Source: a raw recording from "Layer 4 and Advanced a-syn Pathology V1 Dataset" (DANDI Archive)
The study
Alpha-synuclein preformed fibrils, which seed Lewy-like aggregates as in Parkinson's disease, were injected into mouse primary visual cortex (V1). Neuronal calcium was later imaged there in vivo: layer 4 at 3-6 months, and, in Thy1-jRGECO1a mice, an advanced stage at 11-13 months.

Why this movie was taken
It is one of many recordings made to follow V1 activity, not chosen for its content. It shows a live Thy1-jRGECO1a mouse 11 months after injection; whether it received fibrils or was a control is not stated. Two-photon imaging of jRGECO1a, a red calcium indicator in excitatory neurons: brighter when they fire; it does not label aggregates. The run is labelled DG, read as drifting gratings; stimulus times are not stored. Left: fluorescence, fixed contrast. Right: same field, dF/F above each pixel's 30th percentile, 0% (black) to +59% (white), so falls below baseline are not shown; fine speckle is noise, embossed edges are motion. Raw rate 10 Hz, 4 frames averaged (0.4 s per movie frame); 150 frames, 0-59.6 s, cut from a 1500-frame run. Frames were rigidly aligned and smoothed in time and space, blurring brief or small events; bleaching uncorrected. Scale not recorded; the view may be rotated or mirrored.

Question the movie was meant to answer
What calcium activity, if any, is visible in this V1 field during the visual stimulation run, where and when?

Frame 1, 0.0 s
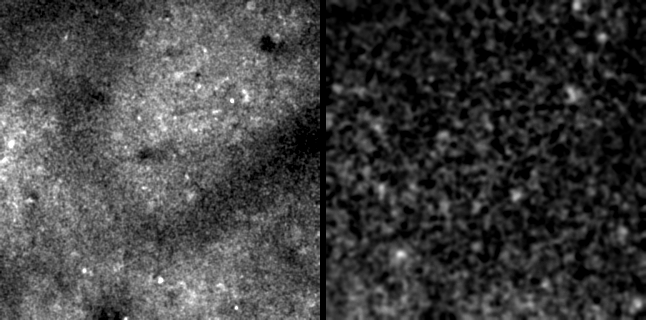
Excitatory neurons in the visual cortex of a live mouse carry jRGECO1a here, a sensor that brightens when spikes open voltage-gated calcium channels and calcium floods the cell; as pumps clear the calcium, the signal fades over a fraction of a second to seconds. In healthy V1, drifting gratings drive sparse subsets of these neurons, each tuned to orientation and direction, while their intermingled dendrites and axons, the neuropil, add a diffuse signal. The wider study asks how long-standing alpha-synuclein pathology alters this activity, but this animal's treatment is unknown and any aggregates are unlabelled.

The neuropil is not at rest as the movie opens: across the field it stands about 9% above its own baseline, crossed by a broad dark band that is probably the shadow of a vessel nearer the surface. Small, sharp bright puncta are scattered through it; they could be sensor trapped in lysosomes, where jRGECO1a is known to accumulate in Thy1 lines too (PMC4846379, PMC6181368), or age pigment, so their brightness alone is not firing. In dF/F, one compact site in the lower-left quadrant stands well above the raised background, near 59%, perhaps an active cell body or process, and a few weaker spots are near the noise. A single frame cannot show whether they are rising or decaying, or tied to a grating.

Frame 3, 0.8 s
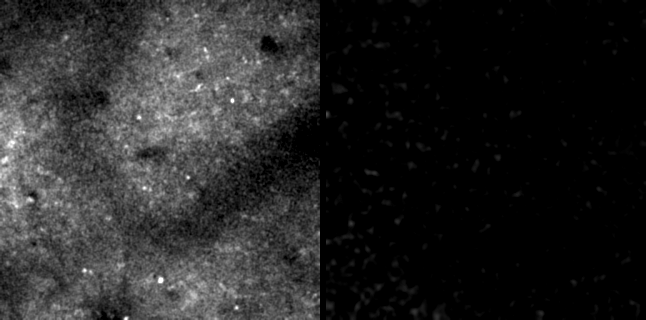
The compact site in the lower-left quadrant is losing signal: it falls from about 59% to 29% by 0.4 s and to background by 0.8 s, in the same place. This would fit an active neuron or process clearing calcium after firing that began before the movie; in Thy1-jRGECO1a lines, responses in V1 halve in about 0.11-0.18 s (PMC6181368), so most would be gone in this time. No new focal response replaces it.

The surrounding tissue falls too, almost everywhere and including the vessel-shadow band, from about 9% above baseline to about 6% below it. A shared drop in neuropil calcium is the best reading. Static bright puncta keep their brightness above the local background, and the dark vessel- or cell-sized profiles keep their contrast on average, which argues against a fall in illumination or a marked slip in depth; the grainier first frame makes their outlines look different. The excerpt starts well into the run, so this is not a recording onset. The site falls further than its surroundings, so its fading is probably a real calcium decay, but nothing here ties it to a grating.

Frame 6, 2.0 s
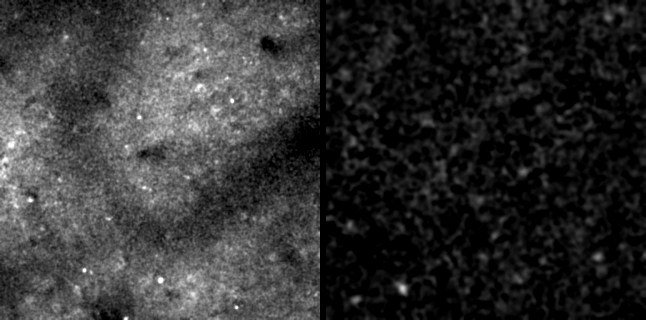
A small neuronal structure near the bottom edge of the lower-left quadrant is now probably firing. Its jRGECO1a signal emerges by 1.2 s at about 33%, is stronger at 1.6 s and is still near 50% at 2.0 s, with a short faint extension on one side. This fits calcium entering during a burst and not yet being cleared, in a soma or a dendrite crossing the plane. It leads the surrounding tissue, which is still mostly at or below baseline at 1.2 s, and it does not coincide with a persistent bright punctum, so a field-wide brightness change alone would not explain it. A weaker site nearer the left edge also persists from 1.2 s.

The neuropil then rises diffusely, most clearly by 2.0 s. Shared synaptic input is the likelier cause, since the static puncta and dark profiles barely change while it climbs. A few other faint spots at 2.0 s are too brief to call responses, and no grating timing is available to link to either site.

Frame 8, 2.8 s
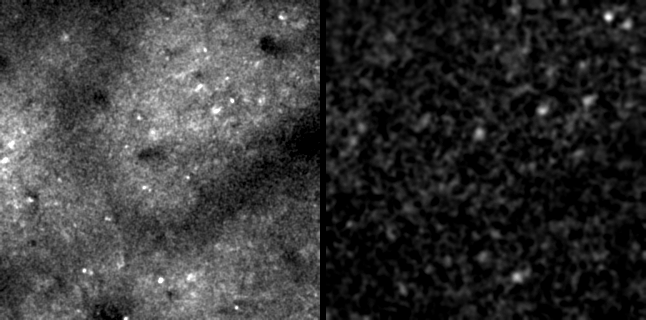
Several small, separate structures across the field now brighten within about 0.8 s, most simply read as calcium entering a sparse, scattered set of neurons or their processes. Sites near the upper-right corner, in the middle of the upper-right quadrant and near the bottom, right of the midline, are up by 2.4 s. By 2.8 s the mid-quadrant site has strengthened, the corner and bottom ones hold near 58% and 41%, and a close neighbour of the corner site and two more sites in the upper half join them. Meanwhile, the earlier site near the bottom edge falls to about half its 2.0 s level, as expected if its calcium is being cleared.

The staggered onsets and opposite change at that site argue against a uniform brightness change, and shared visual drive could recruit such a group. The new signals sit on compact bright spots in the fluorescence, while static puncta and dark profiles hold nearly steady, so a depth shift is a weaker alternative. Whether these sites decay in place will help decide.

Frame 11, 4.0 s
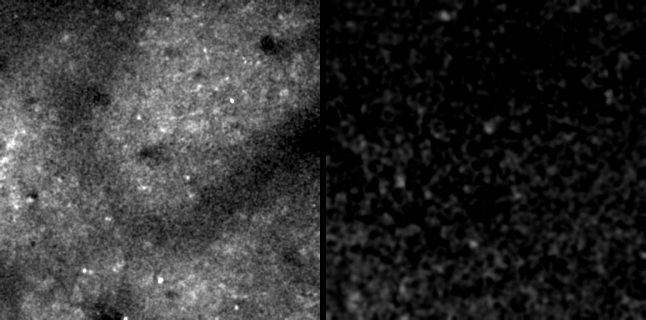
The scattered group from 2.8 s falls back within about 0.8 s, with its members on different schedules. By 3.2 s the first corner site has dropped to half and the left site of the mid-upper-right pair has begun to fall, while the corner neighbour and a site just left of the midline hold on, and another small structure above the pair stays near 32%. By 3.6 s only the corner neighbour and faint remnants are left. Fading in place, one by one, suits neurons or processes clearing calcium after separate bursts.

Depth drift explains this less well: the static puncta and the dark profiles change by only a few per cent, and the sites do not shift sideways as they fade. The upper-right neuropil sinks to baseline or below as tissue toward the bottom edge stays higher, probably a regional difference in activity. At 4.0 s the near-midline site is lost and a weaker spot has risen about one site-width away, at the midline itself; the separation makes it a different structure rather than the same one displaced. A site near the top edge, left of the midline, climbs from about 31% at 3.6 s to 42% and is probably newly active.

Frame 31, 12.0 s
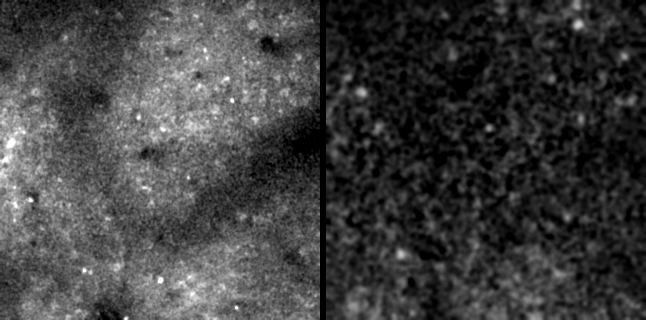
The clearest firing so far comes from small structures, probably somata or dendrites crossing the plane, which load and clear calcium on separate schedules. One near the right edge of the upper-right quadrant climbs from 6.0 s and stays at about 50-80% until 8.8 s, the longest signal yet, and is almost gone by 9.6 s, so repeated spiking probably keeps refilling it. One near the bottom, left of the midline, is up from 6.4 s and fades between 8.0 and 8.8 s. Another, at the bottom right of the midline, peaks near 8.8 s and lingers faintly to 10.0 s. A site just above the right-edge one takes over from 8.8 s, reaches about 54% and is still up at 12.0 s. Nearby puncta stay nearly steady, so calcium fits better here than drift.

Neuropil crests twice across the whole field, at 7.6 and 11.6 s, each time near 15% and highest toward the bottom, and sinks between. The lower-left site seen at 0.0 s returns with the second crest, at about 52%, along with others near the upper-right corner and toward the left edge. Shared input, possibly visual, could pace both crests.

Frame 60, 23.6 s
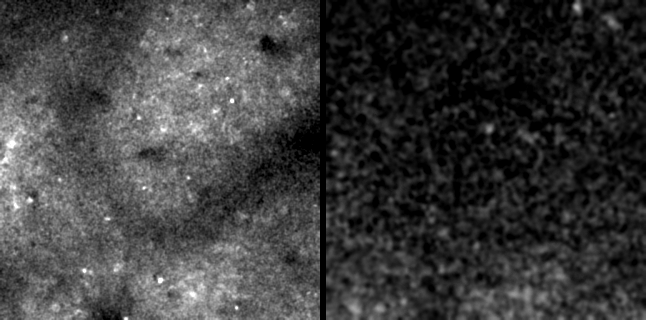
Neurons now divide into those that brighten with the neuropil and those that fire without it. The right-edge structure flashes alone at 13.2-13.6 s, near 64%, while neuropil lies below baseline, and the bottom site right of the midline reaches about 51% at 18.0 s. The neuropil itself falls to a deep trough at 16.8 s and crests near 15.6, 20.0 and 23.6 s, about every 4 s, as it did at 7.6 and 11.6 s.

A small group in the upper-right quadrant gives another clear bout. A neighbouring pair in mid-quadrant loads calcium by 20.8 s and is strong at 21.2 s. One member then fades by 22.0 s while the other stays bright through 22.4 s. Two sites nearer the top appear by 21.2-21.6 s; the left one strengthens to 22.4 s as the right one fades. By 23.2 s only a faint trace of the mid-quadrant site remains. An earlier set, mainly lower left, accompanies the 20.0 s crest and mostly subsides as this group rises.

At 23.6 s the bottom neuropil and a weak midline site are up again. Static puncta barely change through these crests, so a recurring shared input, perhaps one grating after another, fits better than a recurring tissue position. Stimulus times are needed to confirm it.

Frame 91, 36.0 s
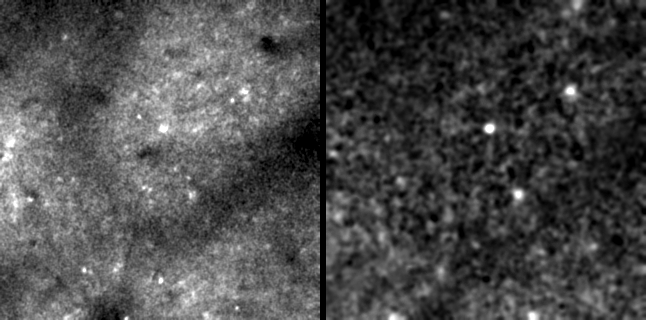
Scattered neurons or their processes probably fire in relays here, with one set clearing calcium as another loads it. The sharpest bout comes at 28.8-30.0 s, between neuropil crests: structures left of the midline in the upper half, at the midline below centre and near the right edge reach about 60-87% together while the rest of the lower field stays near baseline, and one toward the left follows at 29.6-30.4 s.

A pair toward the right edge of the upper-right quadrant is strong by 32.8 s. Its left member wanes from 33.6 s but never clears, while the right one, near 90%, stays bright through 34.0 s, then fades with a short linear extension, perhaps a dendrite or axon. By 35.6 s three other sites dominate: one close to the pair's left member, the midline one and one right of it below centre. They rise within about 0.8 s and remain high at 36.0 s, so clearance is unseen.

Neuropil crests at 27.6, 31.6 and 35.6 s keep the 4 s spacing, and the midline site and its lower neighbour rise with the last two, which suggests a shared periodic drive. Static puncta do dim by about 10-15% from 33 to 36 s, so a slight depth shift probably distorts amplitudes here, though not the earlier bout.

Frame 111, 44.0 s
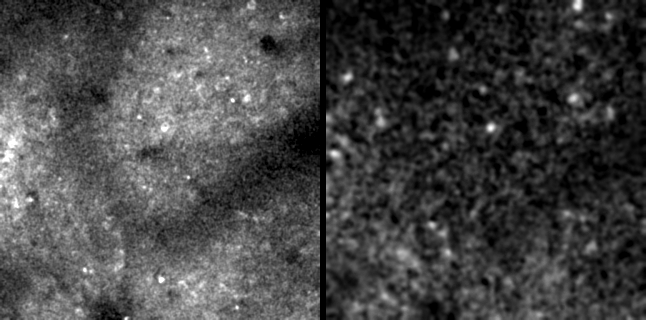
Neurons now switch from joining a field-wide crest to firing on their own. The neuropil reaches its highest level of the movie so far at 39.6 s, about 22% above baseline, with several lower-left sites near 50-100% by 40.0 s; a bottom-edge structure right of the midline leads it, at about 70-80% from 38.0 to 39.2 s. Most lower-left sites fade by 40.8 s. Another set then takes over in the upper half, including sites near the left and right edges. The right one is near 70-90% from 40.8 to 42.4 s while neuropil stays near 4%. The left one strengthens again and elongates by 43.2 s, near 85%, perhaps as a neighbour joins it, then drops sharply by 44.0 s. Holding through low and rising neuropil makes sustained firing their likeliest explanation.

The midline site behaves differently: it is up at 40.0 s, lost from about 40.8 s through 42.8 s, and back at 43.6-44.0 s, each time with a neuropil crest. It returns as a compact spot in the same place, while static puncta hold steady across both crests, so shared visual drive is a better pacemaker than recurring tissue motion, though stimulus times are missing.

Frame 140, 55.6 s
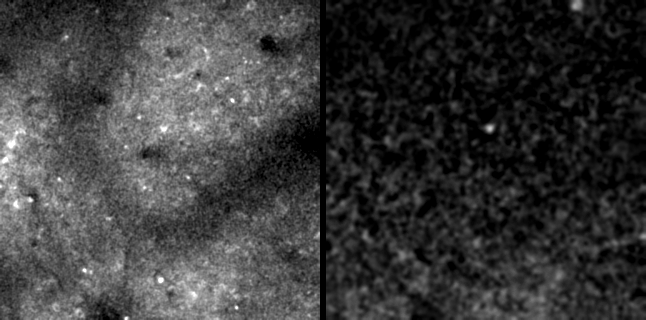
A recurring set of small neurons or processes in the upper-right quadrant fires in three bouts, each time after a field-wide trough. The deepest trough, at 44.8-45.2 s, takes neuropil about 12% below baseline; by 46.0-47.2 s a string of four sites is up, the topmost near 73% and another near 66%, with one more near the bottom right. Much of this set returns at 49.6-51.2 s. After the 52.8 s trough only part of it responds: the topmost and mid-quadrant sites reach about 50% at 53.6-54.0 s, while the strong second member of 46.8 s stays below baseline. Both are lost by 55.2 s as neuropil recovers. Such changing membership would suit neurons that prefer different gratings, or unreliable responses.

The midline site keeps the other schedule: up at 52.0 s, fading through the trough, gone by 54.0 s and back at 55.6 s with the next neuropil crest. Static puncta and dark profiles hold nearly steady through these troughs, so falling calcium explains them better than a shift in depth. Fewer sites and less neuropil signal stand above baseline at 55.6 s than at 44.0 s; the steady puncta make lower activity likelier than bleaching.

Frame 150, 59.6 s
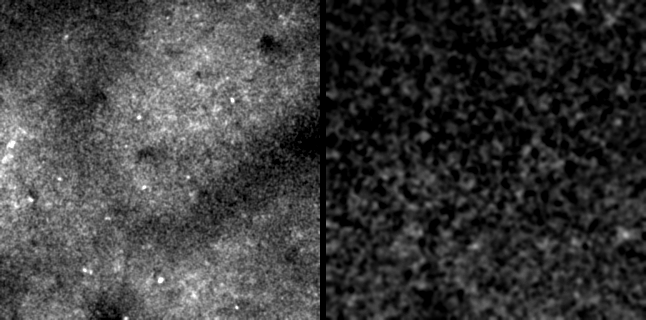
A scattered set of neurons or their processes fires, most likely, just before the movie ends. Their jRGECO1a signals, not evident at 57.6 s, appear at 58.0 s and are strong by 58.4 s: a small structure near the bottom, right of the midline, is brightest at about 74%, and a close pair lies mid-upper-right with a weaker site above. The bottom site and the pair's left member hold through 58.8 s as the right member fades. They match new bright spots in the fluorescence beside steady puncta, favouring calcium entry.

All are nearly lost by 59.6 s as neuropil rises. The decline is already under way at 59.2 s while the puncta stay bright, so calcium clearance explains it; the last frame is grainier, which makes outlines there look softer.

The midline site holds from 55.6 to 56.0 s, fades as the field drops and is only just above background when the movie ends. Overall, the movie supports sparse, intermittent, probable firing on top of a regular neuropil rise and fall; stimulus times are still needed to link either to a grating.

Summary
Spikes in V1 excitatory neurons admit calcium, jRGECO1a brightens, and clearance dims it. Two patterns run through this minute. Small structures, probably somata or processes, brighten sparsely for about 0.4-3 s: near the bottom edge at 1.2-2.4 s, a scattered group at 2.4-3.6 s, several structures at 6.0-10.0 s, a right-edge site alone at 13.2-13.6 s, an upper-right group at 20.8-22.4 s, a bout at 28.8-30.0 s, relays at 32.8-36.0 s, sites near both edges at 40.8-43.6 s, upper-right bouts at 46.0-47.2, 49.6-51.2 and 53.6-54.4 s, and a last set at 58.0-59.2 s.

Beneath them, neuropil across the whole field rises and falls with a period of 4.0 s from start to end, typically by 10-20%, with crests near 7.6, 11.6, 15.6, 20.0, 23.6, 27.6, 31.6, 35.6, 39.6 and 43.6 s and weaker or less regular ones elsewhere. About 30 of 101 compact sites follow the same period, in two groups about 2 s apart. One, including the midline and recurring lower-left sites, rises with the neuropil crest; the other, mostly upper right and lower right, is highest roughly midway between crests.

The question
Largely answered for where and when. Sparse, brief, probable calcium activity occurs across the field, most often in the upper-right quadrant. The best examples are 13.2-13.6, 28.8-30.0, 40.8-42.4 and 46.0-47.2 s, when structures reach 60-90% while neuropil is low or changes little and static puncta stay steady.

The 4 s neuropil rhythm is probably paced by the visual stimulus. Four other grating runs, one earlier run and one a month later from this mouse and one each from two other mice, share the 4.0 s period, and in three runs, from two mice including this one, it crests at a similar time after the run began; a fifth shows no clear rhythm. Stray screen light does not fit well, because the swing grows with tissue brightness instead of adding a constant. A change in illumination or tissue position does not fit either: static puncta do not follow the rhythm and the field does not shift with it. In other work, V1 neuropil answers gratings more reliably than nearby somata (PMC5519560). Stimulus times are missing, so which part of each cycle is grating, and any tuning, cannot be read. A slight depth shift is likely only near 33-37 s, when the puncta dim. Treatment is unknown and aggregates are unlabelled, so nothing here bears on pathology.

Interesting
1. The two groups of sites keep opposite phases, agreeing to about 0.15 s between the first and second halves of the movie. They could prefer different parts of each trial, such as grating onset and offset, but the stimulus log is needed to assign them. My confidence is high in the phases and moderate that they are visual. Stimulus-sorted averages over all 1500 frames and a blank-screen run would test it.

2. The recurring lower-left site joins some crests (0, 12, 15.6, 28 and 32 s, and more weakly 20, 44, 47.6 and 56 s) but barely others (4, 24, 36, 40 and 52 s). Likewise, one upper-right site fires at 46.8 and 50.4 s but not at 53.6 s, when its neighbours do. Neurons preferring some gratings would skip cycles this way, and so would unreliable ones. Over 15 cycles no repeating sequence of directions emerges. My confidence is low to moderate; direction-sorted trials would decide.

3. A few strong events, such as the right-edge site at 6.0-8.8 s or another near the right edge at 40.8-42.4 s, show no clear 4 s locking. They may be rare preferred-stimulus responses or spontaneous firing. My confidence is low. Repeated presentations of each direction, with running and pupil records, would separate these.

